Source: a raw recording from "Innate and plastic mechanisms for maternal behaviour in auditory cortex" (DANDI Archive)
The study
The authors image calcium in excitatory or inhibitory neurons of the auditory cortex of female mice during pure tones, recorded pup distress calls, and calls morphed to be faster or slower. They ask how much of the cortex's sensitivity to pup calls is innate, and how experience with pups and oxytocin shape it.

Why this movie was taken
Mouse NV108 (C57BL/6) is a pup-naive virgin female never co-housed with pups, a control for repeated exposure to sounds under the microscope on three consecutive days; this is day 2. Pure tones in half-octave steps were played, but sound times are not stored. In vivo two-photon imaging of excitatory neurons, one grey panel; a cell brightens as calcium rises with firing. The indicator is not named. The clip covers 0 to 58.11 s (228 frames, about 0.26 s apart), an excerpt from raw frames 824-1057 of 1450. A 7-frame (1.8 s) running mean and 1.3 px smoothing blur fast events; fine flicker is photon noise. Fixed contrast, gamma 0.85, enlarged 1.5-fold, no motion or bleaching correction; possibly rotated or mirrored. No scale. Not chosen for its content; it may be uneventful.

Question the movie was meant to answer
Do any excitatory neurons change in brightness while tones are played, and if so which, when and how often?

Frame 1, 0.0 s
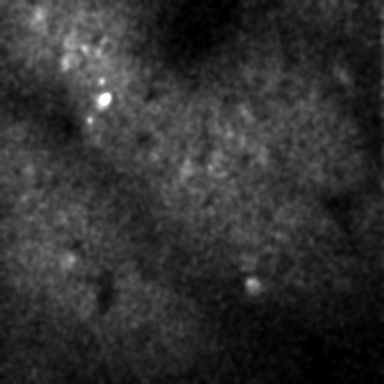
Excitatory neurons of the auditory cortex are being watched here through a calcium indicator, in a virgin female that has never lived with pups. From other work, tones reach these cells through the auditory thalamus. Spikes open voltage-gated calcium channels, and the indicator brightens within tenths of a second, then fades over about a second as calcium is pumped out. Local inhibition normally keeps such responses brief and sparse, and each cell favours certain frequencies. The experiment asks which cells the tones recruit, and how reliably.

At this moment most of the population looks quiet. Faint, mottled neuropil, the mesh of dendrites and axons, fills the tissue, and only a few somata stand out, some as rings, which suggests indicator kept out of the nucleus. Dark bands and gaps are probably blood vessels or their shadows, where no labelled neurons contribute.

One compact body with two small spots beside it is far brighter than anything else, and a separate round cell is moderately bright. A single frame cannot tell firing from high resting calcium, heavy indicator expression or autofluorescent deposits. The brightest body is also saturated, so further rises in it would be hidden. Only brightening followed by decay would reveal activity.

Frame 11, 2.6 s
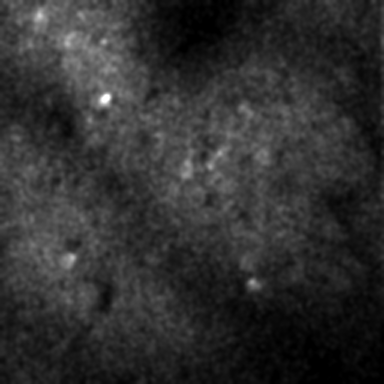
Several excitatory cells that were already bright are now dimming, most simply because they are pumping out calcium after activity that began before the clip. The brightest body loses about a third of its signal by 2.6 s, with its saturated outline shrinking as it does so. The round cell near the lower edge of the labelled tissue falls by a similar fraction. The two small spots beside the brightest body, probably neurites, fade too, the upper by about 1.3 s and the lower more gradually, and so does a patch among the upper-left somata.

A change in imaging depth could also dim cells, but it should alter the surrounding tissue as well. Here the neuropil keeps its texture, and the small unlabelled gaps flicker no more than photon noise would make them. A slight wobble could still affect the thinnest spots.

A short oblique process beside the central cells becomes a little clearer, perhaps a dendrite with weakly raised calcium. No soma shows a clear rise, so there is no candidate tone response yet.

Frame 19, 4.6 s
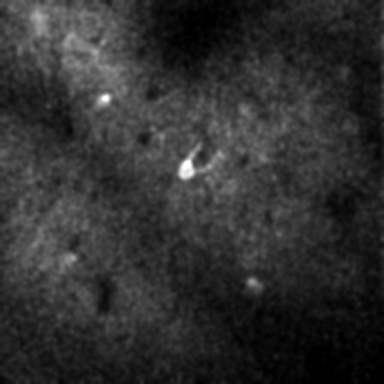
One central excitatory neuron has probably fired a burst. Its soma, already faintly visible at 2.6 s, begins to brighten around 3.3 to 3.6 s and has gained nearly fourfold over the surrounding tissue by 4.6 s. Two processes brighten with it and join the soma, so the oblique process seen earlier is probably one of its dendrites. Action potentials spreading back into dendrites open calcium channels there too, which would light soma and dendrites together. The 1.8 s averaging would stretch even an instant onset into a ramp of this length, so the true rise may have been much faster.

Refocusing is an unlikely cause, because the neuropil around the cell keeps its pattern and the nearby gaps vary only within noise. The formerly brightest body goes on dimming slowly, as expected of a cell still clearing calcium. A second cell, at the upper-left edge of the bright neuropil, starts to brighten from about 4.1 s. The central neuron has not yet decayed, and without sound times I cannot call its event a tone response.

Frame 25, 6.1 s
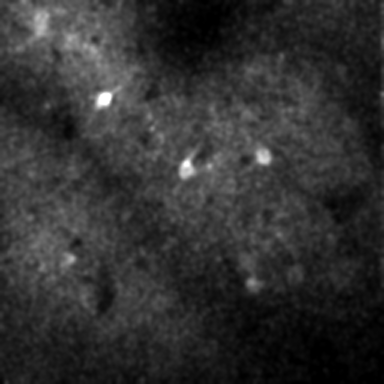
The central neuron now starts to clear calcium, while two other excitatory cells begin to fire at nearly the same time. The central soma peaks at about 5.1 s and has lost roughly 40 percent of its rise by 6.1 s, and its dendrites fade with it, the right one more so. This supplies the decay missing earlier.

The neuron to its right, barely visible until 5.1 s, appears at about 5.4 s and brightens steeply to 6.1 s. The left body, which had been dimming, turns upward just after 5.1 s, and its signal doubles in one second as a short process joins it. A cell at the upper-left edge, rising since about 4.1 s, also nears its peak. The neuropil texture around all these cells holds, so calcium entry explains the rises better than refocusing.

The left body and right-hand neuron start within about a frame or two of each other, so they may share an input. The central neuron preceded them by more than a second, so this is not one event across the population. Without sound times tone drive remains untested.

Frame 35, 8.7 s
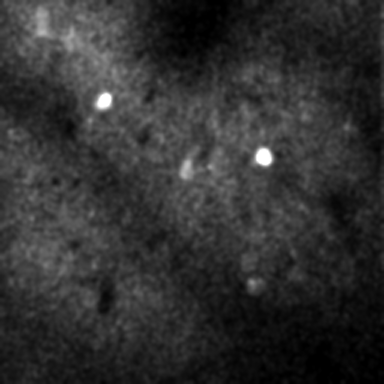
The excitatory neuron on the right keeps firing, adding calcium faster than its pumps remove it. Its soma brightens for about three seconds, longer than the 1.8 s averaging alone could stretch a single brief burst, so the firing probably lasted a second or more or came as repeated bursts. It begins to saturate at about 6.7 s and shows no decay by 8.7 s, though saturation would hide further rises or a partial fall. The dark gap beside it comes and goes only within photon noise, so it gives no reason to suspect a depth change.

The left body behaves similarly but ends sooner, peaking around 7.4 to 7.7 s and starting to fall by 8.7 s. The central neuron continues to dim, its rise half gone about two seconds after its peak. A slow indicator or some residual spiking would give such a fall, and its soma narrows as the glow shrinks. A lower-left soma and the round lower-right cell dim as well, probably clearing calcium from earlier activity.

The cells' staggered rises and falls argue against one shared activation, but their link to tones remains unknown.

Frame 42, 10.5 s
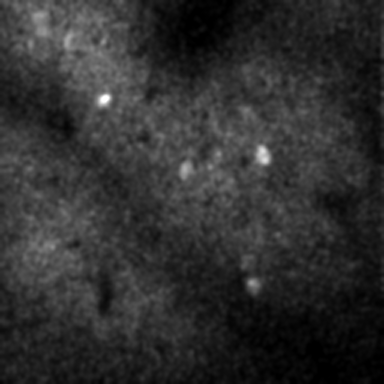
The right-hand excitatory neuron is now clearing calcium after its prolonged firing. Its soma holds near saturation until about 9.0 s, then falls by more than 40 percent by 10.5 s, revealing an uneven, two-lobed interior that saturation had hidden. The left body dims over the same seconds. The two began to brighten almost together, and they now decline together, so they may have shared an episode of input. The tissue around them keeps its texture, and the dark gap beside the right-hand soma changes only within photon noise, so loss of focus is a poor explanation.

The central neuron is back near its starting brightness by 10.5 s, completing a transient of about seven seconds. Its dendrite disappears with the calcium signal, and small changes in its outline are within noise.

The round lower-right soma goes the other way. It roughly doubles in contrast between 8.2 and 10 s, so this cell has probably fired as the right-hand neuron and left body were falling.

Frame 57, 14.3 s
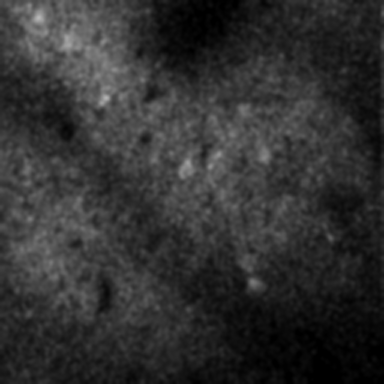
The right-hand excitatory neuron returns to rest, but not as a single smooth decay. Its soma dims little until about 11.8 s, then falls steeply, leaving a faint patch by 13.8 s. Calcium clearance after one burst normally slows as it proceeds, so the shoulder most likely reflects a second, weaker round of spiking around 10 to 11 s that then stopped. The neuropil and the neighbouring gap hold their pattern, so the cell probably did not slip out of the plane.

The left body fades over the same seconds to a weak spot, a gradual decline with a half-time near three seconds. That is slow for one burst, so firing that tapers off, or a slow indicator, is likely.

The central neuron keeps its resting brightness. Its outline, tapered with an upward process at moments, would suit a pyramidal cell but varies only within noise. A small spot at the far right brightens about threefold from 11.3 s, peaks near 12.5 s and fades by 14.3 s, probably calcium in a dendrite or axon crossing the plane. The round lower-right soma stays moderately raised.

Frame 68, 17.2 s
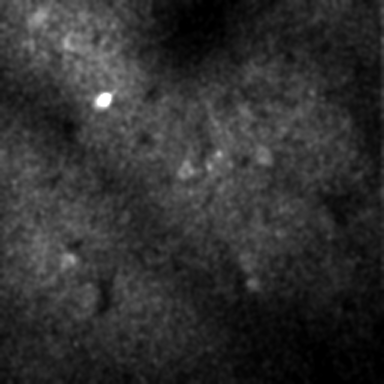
The left body has probably begun firing again. It is weak until about 15.4 s, then climbs from 15.9 s and saturates as a compact oval by 17.2 s, in exactly the place where it had faded. A ramp this long is what 1.8 s averaging makes of a sudden onset, so calcium may have entered abruptly. Re-entry of a bright object into the plane would also brighten it, but the surrounding neuropil keeps its texture, which argues against a change of depth. Saturation hides the peak.

A lower-left soma starts to brighten at about 16.9 s, roughly a second after the left body, perhaps drawn in by related input.

One of the two small spots just right of the central neuron brightens between 14.3 and 15.6 s and loses about a third of its signal by 16.9 s. Because the central neuron itself stays flat, this is probably calcium in a neurite of another cell, or a local event in a dendrite. The right-hand neuron stays faint.

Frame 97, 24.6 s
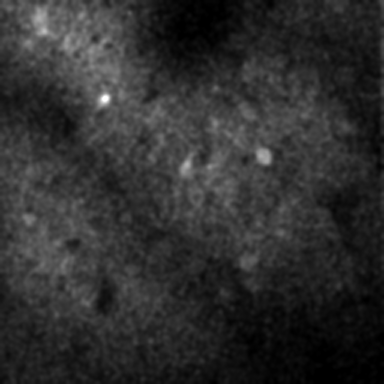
The right-hand excitatory neuron has begun a second bout of firing, about 18 s after its first began. Its soma stays faint through 23.6 s, then more than doubles in contrast by 24.6 s. The central neuron and the surrounding neuropil stay the same, so a depth shift is unlikely. Decay is not yet visible, and tone drive cannot be tested.

Before this, other cells complete transients of their own. The left body peaks at about 18.2 s and then loses calcium slowly, its contrast halved by about 22 to 23 s. The lower-left soma peaks at the same moment but falls to half in little more than a second, so it probably fired more briefly. At the upper-left edge of the bright neuropil a cell that was near background brightens strongly from about 19.5 s, peaks at 21.8 s and is only partly recovered by 24.6 s. It is the same body that was active around 6 s. Small spots near the upper-left cluster light up and fade over nearly the same seconds and may be neurites of that cell or others.

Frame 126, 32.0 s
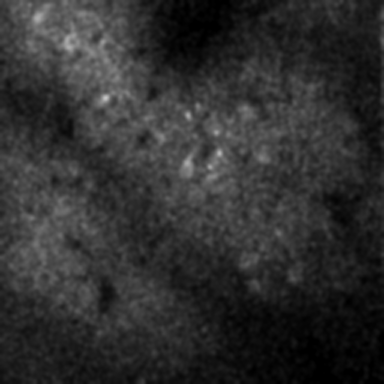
The right-hand excitatory neuron completes its second bout: calcium peaks near 25.3 to 25.6 s, falls to half over about 2.3 s, and leaves a faint soma from about 29 s onward. The fall slows toward the end, as expected when spiking stops and pumps clear calcium. The central neuron and the neuropil texture stay unchanged throughout, so loss of the plane is unlikely. This bout is weaker and briefer than the first.

The small round lower-right soma, barely visible at 24.6 s, triples in contrast by 26.6 s and is largely back by 29.4 s, so it too has fired. It starts about one second after the right-hand neuron, which makes a single synchronous input less likely than a loosely shared episode, though without sound times neither can be tied to a tone.

The left body goes on fading to a weak spot by 30.7 s, a continuation of its slow calcium decline. Between 30.7 and 32.0 s several bright points appear beside and above the central neuron. They rise together while the central soma stays flat, so they are probably stretches of another cell's dendrite or axon.

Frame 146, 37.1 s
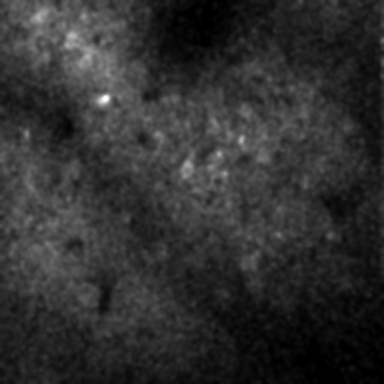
The left body fires again, more weakly than before. It changes little to 32.8 s, climbs to a peak near 34.6 s at a little over half its earlier height, and has lost about a third of that rise by 37.1 s. A fast rise followed by a slower fall is what calcium entry and clearance produce, and the surrounding neuropil keeps its texture, so a change of depth is not needed to explain it.

The points beside the central neuron also behave like active neurites. The brightest fades by about 33.8 s, brightens again to a second peak at 36.1 s and is falling by 37.1 s. The small far-right spot shows its own transient at about 36 s. Since the somata nearby stay flat, these neurites probably belong to cells outside the plane, or carry local dendritic calcium.

The central neuron shows no transient, and the right-hand neuron sinks to its lowest level so far, so its second bout is not followed by a third here. The upper-left somata change little. No shared population response is visible, and tone drive remains untested.

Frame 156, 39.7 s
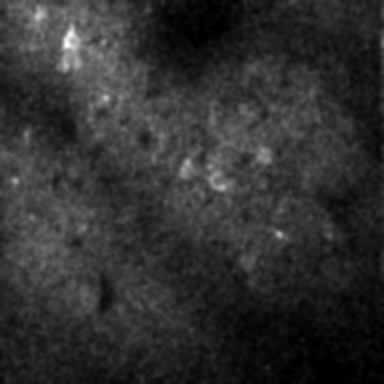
Several excitatory neurons are activated nearly together, the clearest shared onset so far. An upper-left neuron brightens abruptly between 39.2 and 39.7 s. Its soma tapers into an upward process, which suggests a pyramidal cell and its apical dendrite filling with calcium; the lobes below it rise at the same time and could be basal dendrites or a neighbouring cell. A ring-shaped soma beside the central neuron emerges over the same half second, its dark centre probably a nucleus that excludes the indicator. The right-hand neuron, already creeping upward, rises clearly from about 39.2 s in a third bout.

The neuropil around them keeps its texture, so a sudden depth shift does not explain the jump. Common input, possibly a tone, is plausible, but sound times are missing. Because every cell passes through the same averaging, their close onsets are meaningful even though the rises themselves are blurred.

The left body meanwhile fades, continuing its calcium decline. A lower-right spot, probably a neurite, brightens sharply to a peak near 38.7 s and has lost about 40 percent of that rise by 39.7 s. The central neuron shows no transient. Decay in the newly bright cells is the remaining test.

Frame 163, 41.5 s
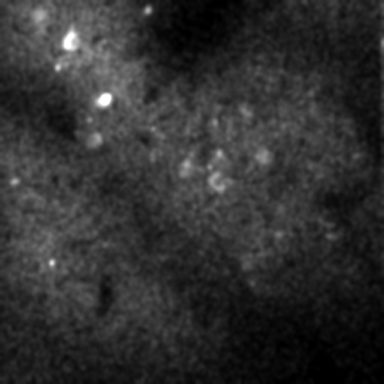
The neurons that switched on near 39.5 s now begin to clear calcium, while a second group switches on. The ring-shaped soma peaks at about 41.0 s and loses nearly half its rise by 41.5 s. The right-hand neuron peaks lower, at 40.4 s, and has lost over 40 percent of its rise. The upper-left pyramidal-like neuron peaks around 41.0 s and has started down, and the lobes below it shrink to one small spot. Decay in the same places where the cells rose supports a shared episode of firing.

About 1.5 s after the first group, the left body jumps from weak at 40.4 s to a saturated oval by 41.5 s. A soma beneath it and a point above the ring-shaped soma begin to brighten within a fraction of a second of it, and a small lower-left spot slightly earlier. So many near-coincident onsets suggest input that arrives in two waves, or activity passing between local groups.

The neuropil texture is unchanged and the small gaps vary only within noise, so refocusing is not a good alternative. Whether tones drive either wave remains untested.

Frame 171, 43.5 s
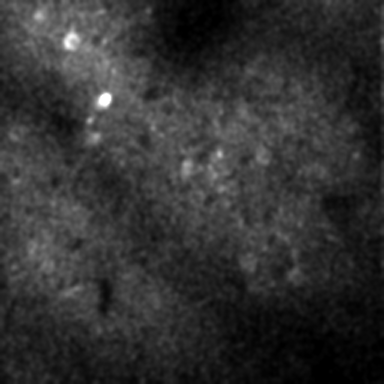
The second group of cells peaks and starts to decay, while the upper-left pyramidal-like neuron stops falling. The left body peaks at about 42.2 s; its core stays saturated, but its total signal has dropped by about 30 percent by 43.5 s. The soma beneath it rises roughly fivefold over its resting contrast, peaks at 42.8 s and falls steeply. These two cells began within about 0.3 s of each other, so they probably share input. The spot between them strengthens later, perhaps a neurite of another cell, and the point above the ring-shaped soma peaks at 42.5 s.

The upper-left soma changes from nearly filled to a ring around a dim centre, as expected when less signal masks a nucleus that excludes the indicator. Its brightness then holds level from about 42.5 to 43.5 s, so some renewed spiking probably offsets clearance. The ring-shaped soma and the right-hand neuron are nearly back to rest.

At lower right, a small soma begins to brighten from about 42.5 s. The diffuse neuropil also brightens by about 5 percent toward 43.5 s, which could be weak activity spread through many fine processes or a small change in illumination.

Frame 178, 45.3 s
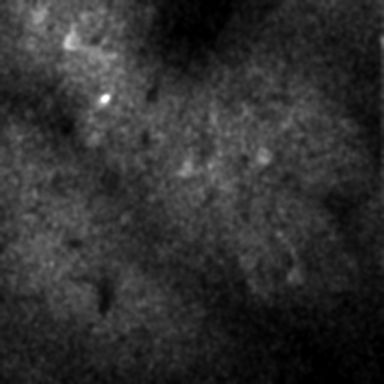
A small lower-right neuron completes its own calcium transient, the clearest new event here. Its soma and a thin curved process joined to it brighten together, peak at about 44.3 s and are falling by 45.3 s. The matched rise marks the process as probably its dendrite, with calcium entering both as spikes spread back into it.

Most other active cells are clearing calcium. The upper-left pyramidal-like neuron holds its level to about 44.0 s, then loses nearly a third of its contrast by 45.3 s, still tapering into its upward process. The left body shrinks to a small, saturated core, and the spot and soma beneath it fade. The diffuse neuropil glow has also gone by 45 s. These declines keep each structure in place and leave the tissue texture unchanged, so clearance explains them better than a slide in depth.

The right-hand neuron begins to brighten again from about 44.8 s and is clearly above its resting level at 45.3 s, probably the start of another bout. The central neuron stays flat.

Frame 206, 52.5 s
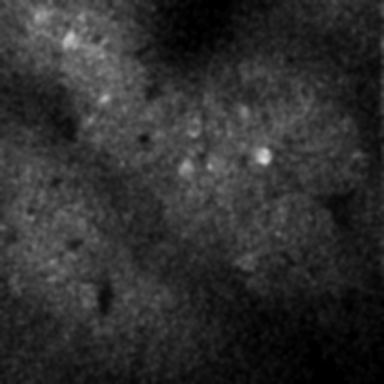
The right-hand excitatory neuron finishes one bout of firing and starts another. The rise that began near 45 s peaks at 46.6 s at about four-fifths the height of its second bout, falls to half in 1.8 s and is back at rest by about 50 s, a complete transient. A new rise then begins at about 51.4 s and by 52.5 s nearly matches the second bout. The central neuron and the neuropil texture stay unchanged, so both are better read as calcium entry than refocusing.

The upper-left pyramidal-like neuron also fires again: its soma more than doubles in contrast between 47.6 and 49.7 s, then falls to half its rise in about a second. The lobes below it hardly change, so they do not simply follow this soma, as its own basal dendrites would be expected to.

A ring-shaped soma above the central neuron emerges from about 49.7 s, peaks at 51.5 s and is down by nearly half at 52.5 s, so it has probably fired once. A small spot near the left body brightens with it. The left body itself keeps fading to its resting level. These staggered changes show no single population response, and tone drive remains untested.

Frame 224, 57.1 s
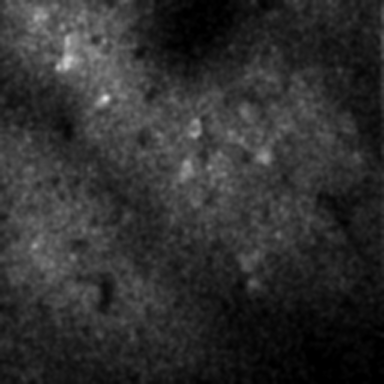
The right-hand excitatory neuron supplies the decay its latest bout lacked. Its soma peaks near 53.0 s, falls most by 54.0 s, pauses briefly and fades to a faint patch by 56.3 s, as expected when spiking stops and pumps clear calcium. The central neuron stays level throughout, supporting a real transient.

Two other structures then rise almost together. The left body, at its lowest near 54.3 s, climbs to a modest peak at about 56.1 s, under half its strongest height, and begins to fade. The patch below the upper-left pyramidal-like neuron brightens from about 54.3 s and again from 56.5 s, while that neuron's soma goes on dimming. A patch that lights up without the soma is hard to explain as its basal dendrites filled by its own spikes; a separate neighbouring cell is likelier. Shared input to this patch and the left body is possible.

The ring-shaped soma above the central neuron brightens a second time from about 55.5 s and peaks near 56.8 s. The tissue texture is steady, so this is probably another bout rather than a return to focus. Whether tones drive any of these cells remains untested.

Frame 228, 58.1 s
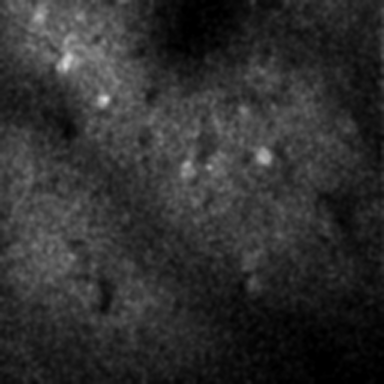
The right-hand excitatory neuron has begun firing again, about four seconds after its last calcium peak. Its soma is at its resting level near 56.8 s, brightens from about 57.1 s, roughly doubles in contrast by 57.9 s and remains a compact, filled body at 58.1 s.

The ring-shaped soma above the central neuron fades at the same time, losing most of its rise by 58.1 s, as expected of a brief second bout followed by clearance. The dark area that seems to widen beside it is no larger a change than photon noise produces elsewhere, and the central neuron's rounder outline likewise falls within noise. The patch below the upper-left neuron peaks around 57.4 s while that soma stays dim, supporting the view that it belongs to another cell. The left body stays weak, with no new transient.

The clip ends before the right-hand neuron's rise can decay. It remains the best candidate for repeated firing, at irregular intervals, but nothing here links it to tones.

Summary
Sound reaches excitatory neurons of the auditory cortex through the thalamus (known from other work). Spikes then admit calcium, the indicator brightens, and pumps restore the resting level. Here activity is sparse and mostly staggered: a few cells in one plane brighten and fade over seconds while the rest stay quiet. In awake rats, too, sounds typically drive fewer than 5 percent of auditory cortical neurons strongly at any instant [PMC2214813]. The neuropil texture stays the same throughout, and small unlabelled gaps vary no more than photon noise allows, so these changes are better read as calcium than as movement in depth; in another mouse's recording from the same dataset, a real loss of the plane was obvious in the same texture. A slight wobble could still affect the thinnest neurites. A central neuron fires once, peaking at 5.1 s. A neuron to its right rises six times. A left body rises five times, and other somata once or twice each. Onsets are densest between about 39 and 42 s, when some eight cells and neurites switch on in two waves.

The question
Yes, some excitatory neurons change in brightness. The right-hand neuron has five complete transients, peaking at about 8.4 s (saturated, 5.4 to 13.8 s), 25.3 s, 40.4 s, 46.6 s and 53.0 s, and an unfinished rise from 57.1 s. The left body is already bright at 0 s and rises again to peaks near 7.5, 18.2, 34.6, 42.2 and 56.1 s. The upper-left pyramidal-like neuron peaks at 41.0 and 49.7 s, and a cell at the upper-left edge at 6.1 and 21.8 s. A ring-shaped soma beside the central neuron peaks at 41.0 s, one above it at 51.5 and 56.8 s, a soma under the left body at 42.8 s, a lower-left soma at 18.2 s, the round lower-right cell at about 10.0 and 26.6 s (with a smaller rise near 5.4 s), and a lower-right cell with a curved dendrite most clearly at 44.3 s. The central neuron is flat after its single event. Averaging over 1.8 s hides weak or brief events, so counts are minimums. Without sound times, none can be called a tone response.

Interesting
1. The right-hand neuron fires at irregular intervals that shorten from about 18 s to 5 or 6 s, and its first event is the largest. This could be selective tone responses, spontaneous bursts or changing arousal. I am confident of repeated activity, but not of its cause. Aligning traces to tone times, with silent trials and pupil tracking, would separate these.

2. Between 39.2 and 41.7 s an upper-left neuron, a ring-shaped soma and the right-hand neuron switch on, then about 1.5 s later the left body, the soma beneath it and nearby neurites. The left body and right-hand neuron also began together just after 5.1 s. Two sounds in succession, or spontaneous activity passing through local circuits, could do this. Clustering by chance in one minute is possible too. Repeated presentations with known sound times would show whether the same groups recur.

3. The patch below the upper-left neuron probably belongs to another cell. Both rise near 39.5 s, but the soma brightens without the patch at 49.7 s, and the patch brightens without the soma at 57.4 s. Local dendritic calcium remains possible. Confidence is moderate. A structural stack would show whether they connect.

4. Transients fade slowly: the right-hand neuron halves in 1 to 2.3 s, the left body in about 2.6 to 3.8 s. Reported half-decays for GCaMP6 range from about 0.14 s to 1.8 s, depending on variant and expression [PMC4177405]. The left body's slower decline could mean firing that tapers off, or high indicator levels. Simultaneous spike recording would decide.

